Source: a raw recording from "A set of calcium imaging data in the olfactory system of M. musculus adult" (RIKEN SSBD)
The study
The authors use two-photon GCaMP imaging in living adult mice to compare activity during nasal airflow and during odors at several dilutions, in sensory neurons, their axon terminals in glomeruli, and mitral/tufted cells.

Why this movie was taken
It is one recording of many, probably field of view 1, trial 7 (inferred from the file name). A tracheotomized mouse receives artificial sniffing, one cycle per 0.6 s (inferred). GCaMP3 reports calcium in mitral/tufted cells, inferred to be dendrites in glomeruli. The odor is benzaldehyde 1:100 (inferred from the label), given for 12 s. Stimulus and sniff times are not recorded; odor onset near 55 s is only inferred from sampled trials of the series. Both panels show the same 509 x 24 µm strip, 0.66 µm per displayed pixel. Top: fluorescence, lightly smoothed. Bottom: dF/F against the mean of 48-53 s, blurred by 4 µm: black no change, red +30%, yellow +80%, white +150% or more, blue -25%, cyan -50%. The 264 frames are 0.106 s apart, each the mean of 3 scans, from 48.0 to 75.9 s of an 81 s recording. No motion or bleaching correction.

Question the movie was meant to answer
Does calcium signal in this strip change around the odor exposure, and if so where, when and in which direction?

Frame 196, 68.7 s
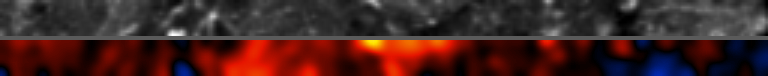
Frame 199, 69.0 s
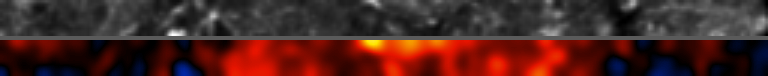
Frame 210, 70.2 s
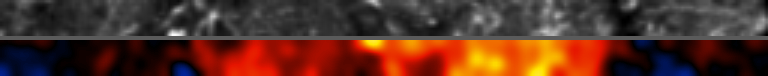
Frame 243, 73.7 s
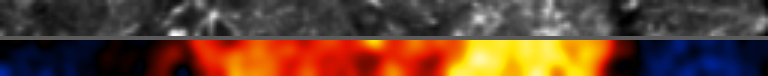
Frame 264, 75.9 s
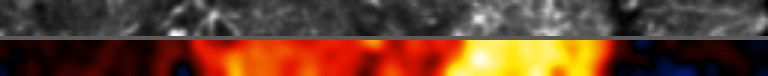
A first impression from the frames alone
After a pause, the strongest glomerulus comes back to a level above where it ended during odor. Frames and notes: the stretch runs down to about +55-70% late in the presumed odor, falls to about +5% by 68.8 s, then climbs sniff by sniff from 69.0 s to a cycle average near +90-100%, held to the last frame. Its borders do not move, and the patch and the opposite end stay near baseline. Known: clearance of odor or calcium should give a fading tail, not a growing response about 8 s after offset. Inference: lower residual benzaldehyde may drive these tufts better than the full concentration did, as if high-affinity sensory neurons recovered from depolarization block or another failure to fire. Rebound of external tufted cells or release from interneuron inhibition could give the same course. The summary says three other trials repeat the return, so a chance event is unlikely. The tail beyond 75.9 s is not shown.

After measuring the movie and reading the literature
Odor response stops, then grows back without odor
In four of four recordings of one spot in one mouse, the most strongly activated region of the smell center went nearly quiet about one second after a strong almond-like odor had presumably ended, then over about five seconds built a new response that followed each artificial sniff about a quarter second later than before; whether traces of odor caused it is untested.

What could not be tested comes first: there is no odor trace, no air-only or lower-dilution trial and no sensory-axon movie, so the cause is open. One animal, field, odor and dilution were examined.

A region driven hard by an odor should fade when the odor stops. Here the strongest stretch falls from about +60-70% late in the presumed odor to +5-7%, then builds a second response to +80-94% in four of four trials. All five of its sub-blocks exceed their late-odor level in every trial (20 of 20), though the return stays far below the early odor response. Half of it is reached 3.2-3.3 s after the last odor-driven sniff, although trials started up to 0.44 s apart. Drift is too small, and averaging three scans or a 4 um blur cannot make a 5 s rise.

Two facts were not in the first reading. First, the return is not unique: stretch A regrows and mid hardly falls, while the right patch and left end are flat in four of four. Second, the strongest stretch's return follows the sniff but about 150 degrees, or 0.25 s, later than in late odor, creeping earlier.

Sniff-locking suggests input arriving with airflow. The most economical reading is dilute benzaldehyde remaining in the nose or tubing, answered by sensitive input once it recovers from the strong exposure. The returning regions started before the flat ones in four of four trials, but by only about one frame. Several measurements speak against a simple version. The left end declined in odor as much as returning regions, yet stayed flat. The lag exceeds the phase spread among regions late in odor. Stretch A returned without a reliable sniff rhythm. The proposed depolarization block is weak, because the stretch still followed every sniff at the end of odor and relief of block should not start with a gap.

Dilute odor re-entering from the delivery line and sniff-gated rebound within the bulb both remain possible.

The source paper could not be read, so whether it plots this is unknown. The nearest paper opened, PMC13066794, reports mostly inverted post-odor activity in mitral/tufted glomeruli. What is left as new, in the passages read, is one excited region going quiet and returning above its late-odor level, phase-delayed. A detector at the nostril and axon imaging would decide between the readings.

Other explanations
1. Stimulus re-entry (about 22%): dead-volume wash-out, leak or valve event delivers dilute odor. For: very regular timing. Against: rise over about 5 s, whereas onset took one or two sniffs. It needs no recovery of sensitivity. Not excluded without a detector trace.
2. Bulbar rebound or release from inhibition (about 20%). For: post-odor activity is published in mitral/tufted glomeruli; airflow input could impose the rhythm; A's return without clear rhythm fits. Against: B's pixels were excited, not suppressed, during odor; its baseline sniff modulation was only 1-3%.
3. Odor released from the nasal lining in the other half of the cycle (a form of the best explanation). For: large lag. Against or open: lag shortens; flow waveform unknown.
4. Motion, focus, saturation or display artefact (about 2%). Against: checks.
5. Slow calcium or indicator clearance (under 1%) for B: its signal grows from near zero. It is possible for part of mid, which hardly dips.

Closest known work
Nearest opened: PMC13066794 (passages). Mouse mitral/tufted glomeruli show post-odor activity lasting seconds or more, mostly inverted relative to the odor response, with rebound after suppression. Same: seconds-long post-odor glomerular activity. Left as new: an excited region goes quiet, then is excited again above its late-odor level, sniff-locked and phase-delayed.

Others:
- PMC11908152 (passages opened): sensitive mitral/tufted glomeruli can respond less to stronger odor, benzaldehyde included; explained by bulbar inhibition. No post-odor return in passages read.
- PMC4585128 (passages opened): habituation after 30 s of odor is largely peripheral; recovers over minutes, much slower than here.
- PMC6045664 (passages opened): chloride current may limit sensory-neuron firing in strong odor through sodium-channel inactivation; mechanism only.
- PMC3578271 (passages opened): off-responses and rebound in juxtaglomerular neurons.
- PMC4219419 (passages opened): occasional mitral off-responses, none in almost 1000 external tufted cell-odor pairs.
- PMC6397952 (passages opened): mitral/tufted cells signal concentration decrements within a sniff; faster.
- PMC6666444 (Lecoq 2009; not in open collection): peripheral adaptation at high odor concentration, known through citations; may be the nearest on mechanism.
- Patterson 2013 on the odor afterimage: recalled, not opened.

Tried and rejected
- Drift or focus: too small in four movies.
- Event fixed on the recording clock: rejected, the return follows each trial's own odor end. A valve event timed from odor onset is not rejected.
- Light spill from R or L: rejected, both are flat.
- Carry-over of a remaining tail: the map at 68-68.9 s poorly predicts the return along the strip (r 0.07-0.42).
- Phase lag as a fitting or ROI artefact: same by fit, cycle average and peak times, in all sub-blocks and over tested clock frequencies. Caution: fitted sniff frequency during the return is slightly higher (1.677-1.688 against 1.658-1.661 Hz), which reflects the creeping phase or a changing clock. L's own phase also shifted by about 70-100 degrees earlier between baseline and the end, opposite in direction, so there is no perfect phase clock.
- Processing: 3-scan averaging cannot create a 5 s rise; the 4 um blur spreads borders only. The gray panel independently shows it. The excerpt stops at 75.9 s, so the fate of the plateau is unknown.
- Decline during odor as a predictor of return: failed, see L.

